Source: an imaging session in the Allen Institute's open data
# A slow licking beat in motor cortex, and a neuron that earns its water off the beat

A mouse in this experiment could get water only by activating one chosen neuron in its motor cortex. Seven seconds after the second reward, two other cells began to pulse together, about once every 1.7 seconds. They had been nearly quiet until then. They kept returning to this beat for the remaining 23 minutes, although nothing in the task rewarded it.

When the water spout was close enough to touch, most pulses marked the starts of short bouts of licking. When the spout was far away they carried on at the same rate, and drinking reliably stopped them. The chosen neuron sometimes joined the beat, but the bursts with which it earned water kept no time with it. They came with a rise in other cells and a small movement of the brain. The rewarded neuron thus seems to take part in two kinds of action: licking, and some other movement that went unseen.

## The circuit and the task

The cells lie 125 µm below the surface of primary motor cortex, in upper layer 2/3, in a five-month-old male mouse. Excitatory neurons in this layer are known to combine input from sensory cortex, frontal cortex and thalamus, and to drive the deeper neurons that project to the brainstem and spinal cord. In this mouse, excitatory neurons made the calcium indicator GCaMP6s, which brightens when a cell fires. Activity is given as ΔF/F, the percentage rise above a cell's baseline brightness.

Twenty hand-picked cells were followed at 19 frames per second, through 3.5 minutes of rest and then 24 minutes of the task. Each signal includes some light from the neuropil, the surrounding mesh of axons and dendrites.

One cell, the conditioned neuron, controlled a motorised spout. After a tone, the spout stepped towards the mouth whenever that cell's brightness exceeded a fixed threshold, and stepped faster the brighter it was. If the spout covered 6 mm within ten seconds, a lick released water. The spout then stayed in reach for about seven seconds, until the next trial, which could begin only once the neuron had been quiet for half a second. The mouse succeeded on 60 of 103 trials, taking a median of 4.0 s. It licked promptly from the first success onwards, so it probably knew the apparatus, but its training history is not available.

A pulse of blue light, typically 2.4 s long, followed each trial, starting 2.3 s after any water. The protocol calls it photostimulation and the mouse had received an unidentified virus, so it may have acted on neurons, but its target is not recorded. Average activity did not measurably change when the pulse followed a failed trial. All the measurements below come from this one session.

## Two cells take up a slow beat

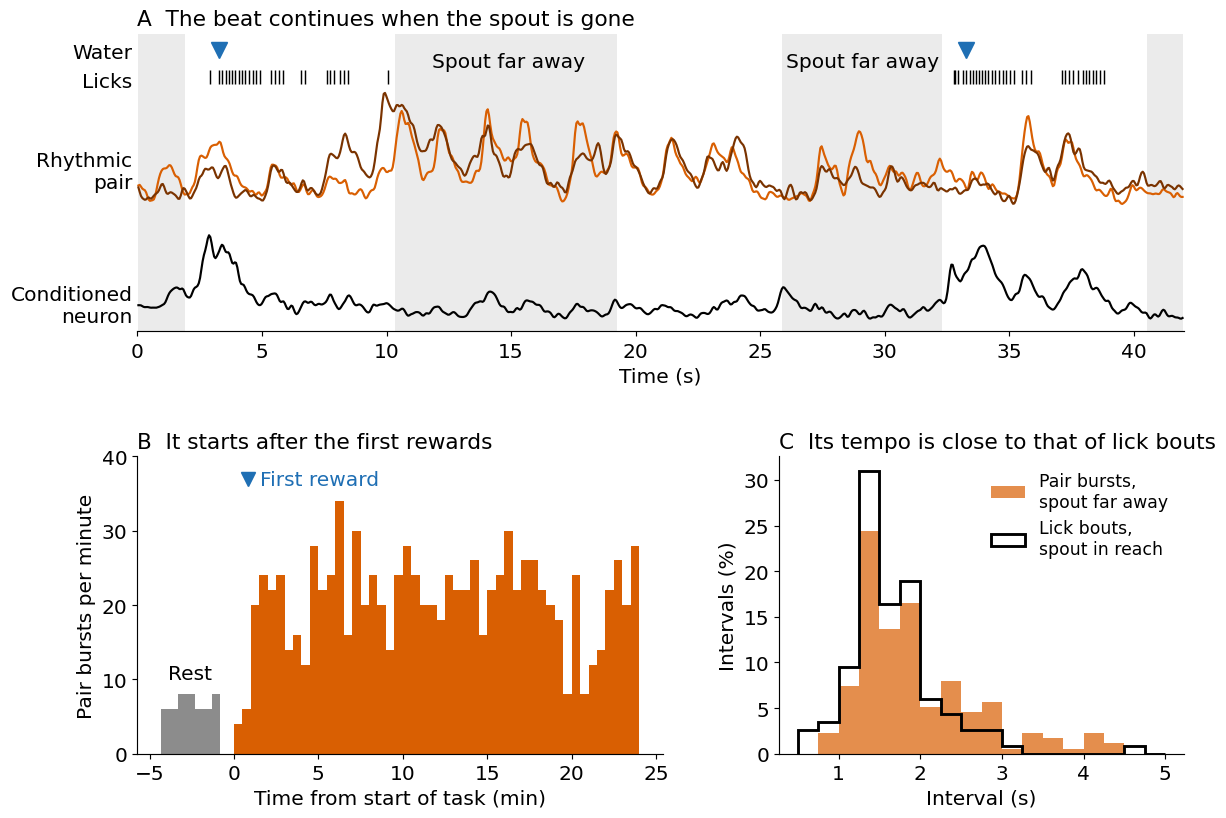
The two cells, called the rhythmic pair here, rose and fell almost as one. Their correlation was 0.77, against 0.09 for a typical pair of cells. They produced 21 joint bursts per minute during the task and 7 per minute at rest. Large bursts, of at least 100% ΔF/F, came about ten times per minute in the task and only once or twice per minute at rest.

Starting the task was not enough to wake them. Through the first three trials, which brought tones but no water, they burst only four times per minute. The first sustained train began 67 s into the task, just after the second reward. From then on bursts came in loose trains at about 0.6 per second, losing strict time within a cycle or two, with pauses and one weaker spell near the twentieth minute.

An abrupt onset that then persists looks like a change in the animal's state more than like gradual strengthening of synapses. A plausible guess is that the first drops of water switched the mouse from waiting to actively seeking more. The onset happened only once, so its link to reward could be a coincidence.

## The beat marks the start of lick bouts, and continues without a spout

After drinking, the mouse kept returning to the spout in short follow-up bouts. These lasted a median of half a second and began about 1.5 s apart. The pair burst at the start of 61% of the 175 follow-up bouts, where chance would give 31%. Conversely, 70% of its bursts in these periods fell at the start of a bout. Its signal began to climb about 0.2 s before the tongue touched the spout and peaked 0.2 s afterwards. That lead is short enough that the mouth may already have been moving.

The rest of the field carried a fainter copy. All 20 cells brightened at the start of a bout, the pair by 70% ΔF/F and the typical other cell by 21%. Some of this is shared neuropil light, but roughly 12 cells still responded once an estimate of the common background was removed. At the frequency of the beat, every cell moved within about 0.1 s of the pair, as expected from either a common input or shared light.

The surprise is what happened when the spout withdrew. For a total of 11 minutes it stood more than 3 mm short of its goal, and it registered no licks at all. The pair burst 23 times per minute during that time, compared with 24 times per minute during follow-up licking. The median interval between bursts was 1.75 s with the spout far away and 1.70 s with it in reach. The beat therefore needs neither touch on the tongue nor the taste of water.

The simplest explanation is that the mouse went on licking at the air, or moving its jaw, in bouts that the spout could not detect. Alternatively, the cortex may receive a rhythmic urge to lick that becomes a movement only when there is a target. Video of the face would separate the two, but none was available. In either case the beat did not predict success. It ran at 23 bursts per minute during successful attempts and 22 during failed ones.

## Drinking quiets the circuit

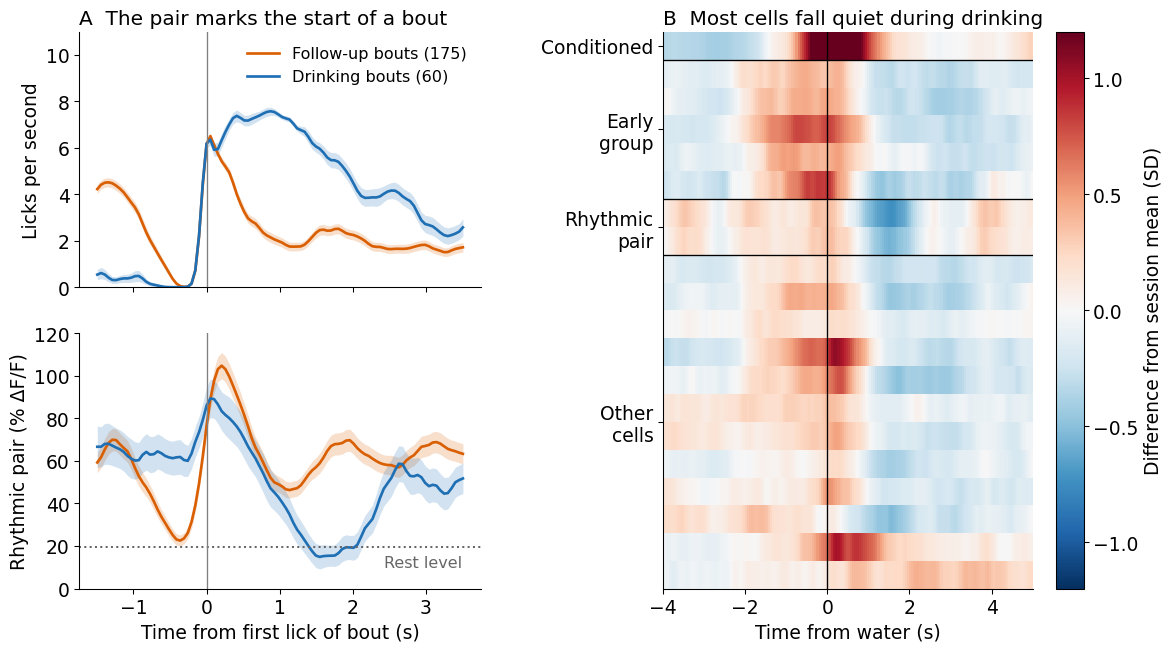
If the pair simply followed the tongue, it should be most active during drinking, when the mouse licked 6.5 times per second in a bout lasting about 2.4 s. Instead it fell to its resting level. Between 0.5 and 1.8 s after water, the pair burst just 4 times over all 60 rewards, where its usual rate predicts 27. It resumed at around two seconds, as continuous drinking broke up into short bouts.

The quiet was widespread. Between 1.2 and 2.2 s after water, 17 of the 19 cells other than the conditioned neuron were below their session average. Together the 19 averaged 30% ΔF/F, compared with 45% over the whole task and 32% at rest. The drop was individually reliable in seven cells, and in at least four after removing the common background. Two cells went the other way and stayed above their average during drinking.

This was more than the aftermath of a burst in the conditioned neuron. Two to three seconds after a rewarded burst, the other cells averaged 34% ΔF/F. At the same delay after an unrewarded burst in a failed trial, they averaged 53%. The blue light came too late to cause the drop.

Other work suggests why. In a neighbouring region, the mouse's anterolateral motor cortex, neurons fire mainly at the start of a lick bout and not for each lick (J Neurosci 2023, PMC10255067). The fast rhythm of the tongue is generally attributed to circuits in the brainstem. The pair fits that division of labour: cortex is engaged when a bout is launched, and a long drink needs no relaunching. Because the cells fell to about their resting level, a withdrawal of excitation would be enough to explain the quiet. These signals cannot show whether inhibition adds to it.

## The conditioned neuron bursts in two different settings

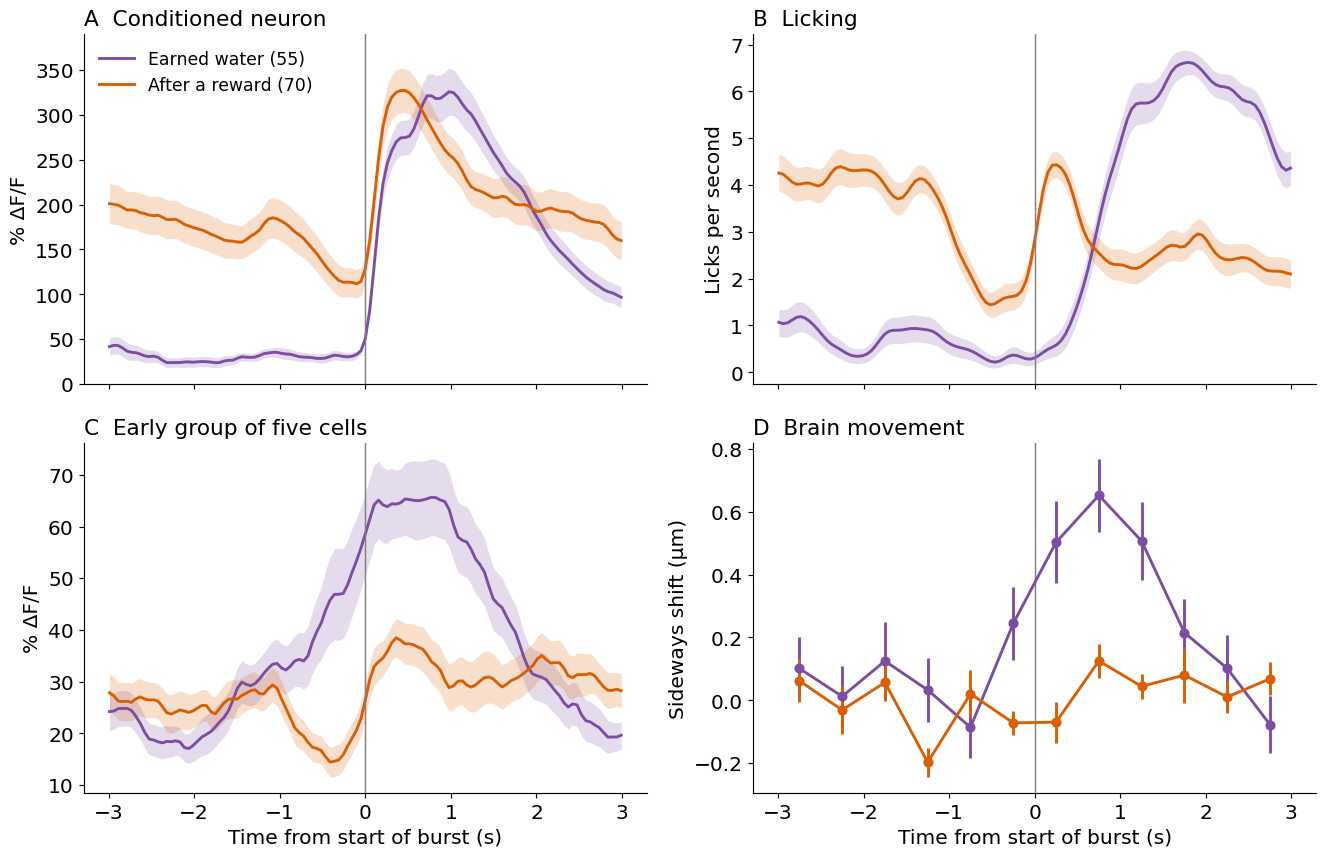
The conditioned neuron produced 175 bursts of at least 100% ΔF/F during the task. Success usually rested on one of them. In 55 of the 60 rewarded trials a burst began shortly before the spout arrived, by a median of 0.9 s. Another 70 bursts came after drinking, when they could earn nothing. Both kinds reached a little over 300% ΔF/F on average, although the later ones started from a higher level.

The bursts after drinking tended to follow the licking beat. Sixty percent began within 0.3 s of the start of a lick bout, against 28% by chance. They clustered on the rising phase of the pair's cycle, with a strength of about 0.5 on a scale from 0 for no preference to 1 for perfect locking. The bursts that earned water scored 0.12, no better than chance.

Those earning bursts had other company. Five cells, picked for rising before rewards and called the early group here, brightened by 44% ΔF/F around them, but by only 9% around the bursts after drinking. This difference survived allowing for burst size, time in the session and common background. The group heads a broader rise: the twelve remaining cells showed the same contrast at about 40% of the size. The brain also shifted sideways by about 0.6 µm during earning bursts, and by about 0.1 µm during the others. Such a shift is tiny beside a cell body and unlikely to create the signals, but it suggests that the mouse was moving its body.

The separation is not absolute. The 35 bursts in failed trials, most of them much smaller, were intermediate, with a 25% rise in the early group and moderate locking to the beat (0.36). The dozen or so large ones came with about the same brain shift as earning bursts, so the movement is not peculiar to success.

The probable mechanism is convergence. One layer 2/3 neuron would receive input related to the mouth and input related to some other action, perhaps a shift of the limbs or posture, and either could bring it to burst. Activity tied to uninstructed movements is widespread in the mouse brain (Nat Neurosci 2025, PMC12779545). A mouse asked to control a single neuron may therefore succeed by using a movement that already drives it.

## A group of cells rises first, but is an unreliable trigger

On rewarded trials the early group reached half of its rise 1.8 s before water, while the conditioned neuron did so 0.7 s before. The group was singled out for this behaviour, which flatters the gap. When early cells were picked on half of the trials and timed on the other half, they still led by 0.7 to 0.8 s. Measured from the conditioned neuron's own bursts, the group's lead was 0.5 s, with a plausible range of 0.2 to 0.8 s.

Several observations argue against a fixed chain from these cells to the conditioned neuron. The detailed order of the responding cells repeated only loosely between alternate trials. The group had no clear lead before bursts in failed trials. Only 41% of its 115 large events had a conditioned-neuron burst within a second, compared with 23% by chance, and only 43% of rewards came with such an event. Across the whole session, the coupling between the two was weak and strongest at a delay of just 0.1 s.

The early group probably reports the beginning of an action that sometimes goes on to recruit the conditioned neuron. Looking back from rewards selects the occasions when it did, which makes the sequence look more orderly than it usually is.

## The conditioned neuron does not wait for the tone

A neuron under skilled control should fire when firing pays. This one burst 6.3 times per minute while it had command of the spout. It burst 5.5 times per minute just after failed trials, when it had none, and 4.9 times per minute at rest. The first two seconds after the tone, which always followed an enforced lull, were unremarkable at 6.8 per minute. No cell had a clear response to the tone once the common background was removed.

The neuron was busiest when bursts were useless, at 10.3 per minute between two and five seconds after water. Blue light covered three quarters of that window and may have contributed, but the rate was still 9 per minute in unlit periods after drinking. The neuron's average signal rose from 43% ΔF/F at rest to 73% in the task, more than twice the average rise in the other cells. Still, 16 of those 19 rose too, and three of them rose by more.

The task thus seems to have raised activity widely but unevenly, probably through arousal and movement, without putting the conditioned neuron under the control of the cue. Single motor cortex neurons can be trained to fire more for reward, as work in rats shows (Sci Rep 2020, PMC7672061). This session offers little sign of such selective learning.

## Success fades while the beat persists

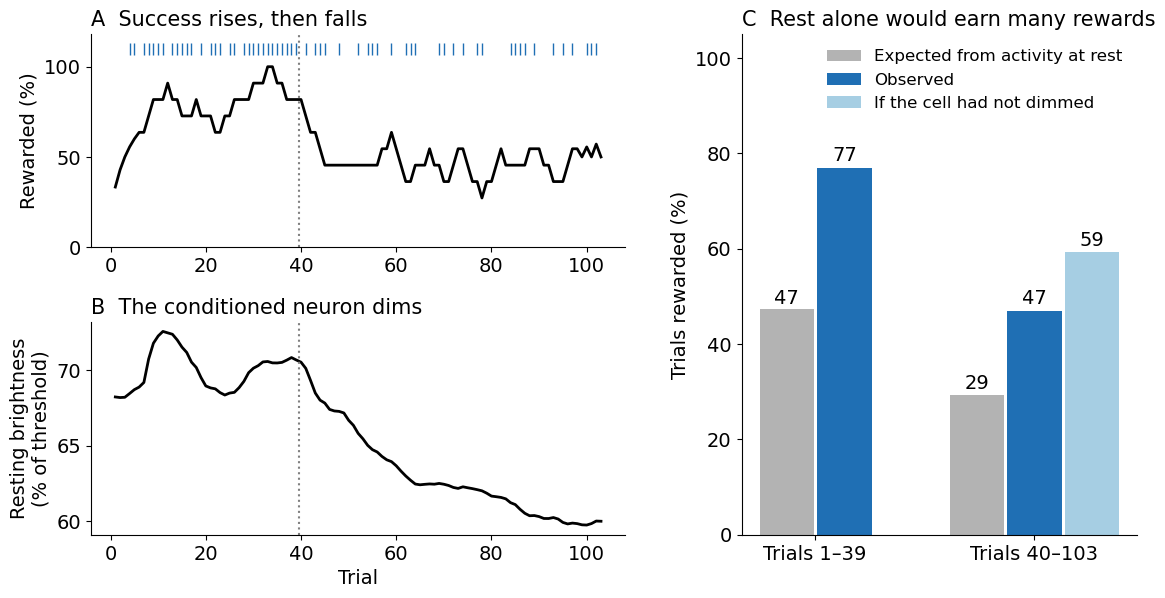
The mouse succeeded on 77% of the first 39 trials and on 47% of the remaining 64. That dividing point was chosen after the fact, but a step this large arose in only 3% of shuffled trial orders.

Much of the success needed no skill. Passed through a close imitation of the spout's rule, the neuron's activity at rest would have earned water on 47% of trials at its early brightness, and on 29% at its later brightness. The mouse beat these figures by 30 and 18 points. However, the rest period holds only about 21 independent trial lengths, so neither margin is secure.

Part of the decline was optical. The neuron's baseline brightness fell by 10% between the two parts of the session while the threshold stayed fixed. The typical cell dimmed by a similar amount, which points to bleaching or slow drift. Restoring the lost brightness would have turned an estimated six to eight of the 34 late failures into successes, recovering 30 to 40% of the drop. The estimate from resting activity, which loses 18 points through dimming alone, puts the share nearer 60%.

The remainder may reflect fewer bursts. During trials their rate fell from 8.3 to 5.5 per minute, although this change alone is not statistically firm. Earning bursts did not shrink relative to baseline. There was little sign of waning thirst. Licks in the first 5.7 s after water, when the spout was always in reach, slipped only from 26 to 24, and the mouse collected every reward and drank just as fast. The pair kept its beat, at 20 bursts per minute early and 22 late. The presumed search for water continued while success became scarcer.

## How far the picture can be trusted

The main uncertainty is the source of the beat. The pair is unlikely to be one cell measured twice, because the two signals had nearly independent frame-to-frame noise and occasional separate bursts. Their joint bursts faded quickly, however, halving in about 0.5 s against roughly 0.7 s in most other cells. Both could be sitting in a patch of strongly lick-related axons or dendrites. The beat is a property of this cortex in either case, but it may partly reflect input to the area and not the firing of two cell bodies.

Brain motion, measured about once a second, is an unlikely source, since its correlation with the pair was only about 0.1. Related transgenic mouse lines can show brief, repeating epileptiform events (eNeuro 2017, PMC5604087). A beat that is scarce at rest, tied to lick bouts and halted by drinking looks much more like behaviour, though no electrical recording was made. The pair responded equally to lick bouts with and without the blue light. Because the light followed every completed trial, a slow effect on activity or performance cannot be excluded.

Twenty chosen cells cannot say how common each kind of neuron is. They do show that a neuron wired to a reward remains part of a circuit occupied with other things, and that equally bright bursts in that neuron can belong to quite different events in the cells around it.

